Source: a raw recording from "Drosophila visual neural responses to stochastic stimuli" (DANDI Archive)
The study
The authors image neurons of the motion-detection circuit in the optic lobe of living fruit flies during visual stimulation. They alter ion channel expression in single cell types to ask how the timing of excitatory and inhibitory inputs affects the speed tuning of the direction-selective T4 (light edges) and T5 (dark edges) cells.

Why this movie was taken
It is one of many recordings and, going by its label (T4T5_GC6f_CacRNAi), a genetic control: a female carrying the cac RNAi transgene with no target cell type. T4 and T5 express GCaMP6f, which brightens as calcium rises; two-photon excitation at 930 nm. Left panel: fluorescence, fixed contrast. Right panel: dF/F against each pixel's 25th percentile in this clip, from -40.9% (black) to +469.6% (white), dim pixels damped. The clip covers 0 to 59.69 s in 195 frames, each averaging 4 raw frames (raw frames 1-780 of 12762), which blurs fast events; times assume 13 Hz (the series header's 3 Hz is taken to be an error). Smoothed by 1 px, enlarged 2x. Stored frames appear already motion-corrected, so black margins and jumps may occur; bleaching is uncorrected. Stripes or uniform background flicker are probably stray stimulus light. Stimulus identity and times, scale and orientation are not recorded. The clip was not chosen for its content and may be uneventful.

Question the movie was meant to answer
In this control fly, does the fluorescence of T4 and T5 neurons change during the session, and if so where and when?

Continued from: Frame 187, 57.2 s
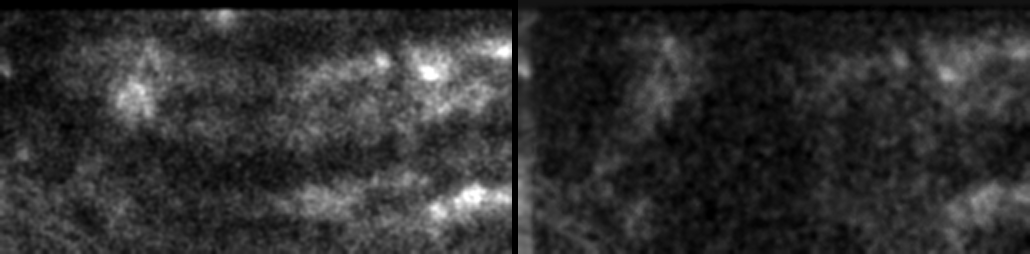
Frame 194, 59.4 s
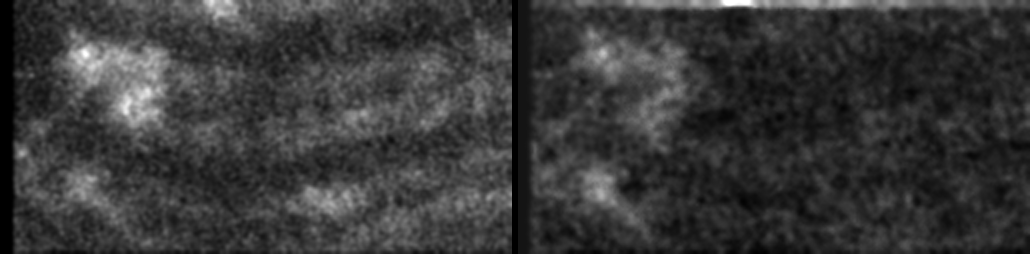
T4 and T5 neurons let the response at one end die, then activity builds at the opposite end. In the upper band, the outermost terminals fade by 57.5 s as inner clusters and a second strip beside the dark gap brighten. That strip still glows at 58.5 s, when a weak dF/F rise also lies farther inward in the lower layer, but both are near baseline by 59.4 s without crossing mid-band. This resembles the far-end response of 8.6 to 10.5 s, which also faded in place, so a true front there is doubtful.

Across the gap at the other end, activity appears at the margin by 58.8 s and passes along the oblique strip by 59.4 s. The nearby upper-band cluster, active throughout, is joined by terminals outward of it. The order and delay after the light began to rise, nearly 3 s, match the start of the first sweep near 10.5 s, so another bright edge is probably entering. Opposite changes at the two ends argue against tissue shift as the cause.

The background has almost doubled since 56.3 s, as display light would. Apart from that, these control cells have responded over this clip in brief, local episodes, with no lasting rise.

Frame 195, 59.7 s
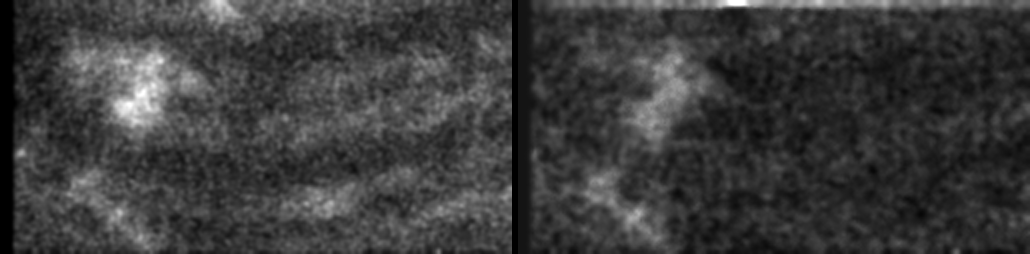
T4 and T5 activity steps inward from the end of the neuropil in two layers at once, supporting my suggestion that a moving feature was entering there. In the upper band, the outermost terminals fall by more than half within 0.3 s, while the inner cluster strengthens and its dF/F edge moves slightly toward mid-band. Across the gap, the oblique strip also lights up farther along. The outward spread I described at 59.4 s was therefore brief, and the net progression is now inward, as in the sweeps near 10 and 23 s.

Such a quick fall fits brief drive followed by GCaMP6f clearance, although slight tissue shift may exaggerate it. Mid-band and the opposite end stay quiet apart from the rising background light, which fits a bright edge and so T4 drive, as near 10.8 s. Matching steps in two layers again fit aligned retinotopic maps. The clip ends during this response, so whether the front crosses mid-band is unknown.

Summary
T4 and T5 neurons compare excitatory and inhibitory inputs arriving with different delays from neighbouring points in visual space, so each cell signals one direction over a limited range of speeds. From other work, their terminals form retinotopic layers in the lobula plate, which the curved GCaMP6f bands probably are.

The cells rested near baseline until about 8 s, then responded in brief, local episodes. Four waves crossed the terminals: inward from one end at 10.7–12.9 s and again at 23.0–25.5 s, then in the reverse direction at 33–37 s and 46–48.7 s. All four moved at about the same pace. A fifth was starting at 59.7 s. Local responses that barely moved came at 8, 16, 22, 37, 50 and 57 s, with quiet spells between, the longest at about 39–45 s.

A uniform background, present even in the dark gap, rose during the first and third waves and fell around the second and fourth. It is probably display light, so bright edges (T4) and dark edges (T5) probably alternated.

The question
Yes: T4 and T5 fluorescence changes repeatedly, but transiently and locally. Clear responses lie near one end of the upper band (16.0 and 59.7 s), in several strips from mid-band toward the opposite end (34.2 s), and in a mid-band block spanning layers (46.5–46.8 s). Slow changes of the whole field, up to about twofold, are probably stray light and not calcium. No lasting rise in calcium is seen.

Four other control flies show similarly timed background changes and activity peaks near 11–13, 25, 34–35 and 47–48 s, so these waves are very probably visually driven by a shared stimulus. The movie answers where and when for this first minute, but the whole session only partly, since the clip covers 780 of 12,762 raw frames. Without the stimulus record or separated T4 and T5 signals, it cannot establish speed tuning or any effect of cacophony. Tissue shift makes weak changes at the margins uncertain.

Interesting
1. The strips differ by direction. Between mid-band and the end where the first wave began, the two outer strips respond more strongly to inward waves, and the two strips flanking the gap to the reverse ones. The pattern holds for both light-rising and light-falling waves, as expected if T4 and T5 cells of one preferred direction share a layer (PMC5582866). Two strips at once could mean diagonal motion, which engages both component layers (PMC5047565). Confidence is fairly high in the difference and moderate in the cause, with only two waves each way; beyond mid-band the strips mix. Edges in eight directions, with subtype-specific drivers, would test it.

2. The cells fall silent under steady bright light (about 14.5–15.4 and 39–45 s), then respond when edges probably move. Confidence in the silence is high, and moderate in the light level, which is inferred from the background. A photodiode record would settle it.

3. Both ends brighten together each time the background begins to climb (8.0, 32.6 and 56.6 s), before any wave arrives. A brightening response, or an edge entering elsewhere in view, could explain this. Confidence is high in the repeat, low on the cause. Uniform brightening without motion would separate them.

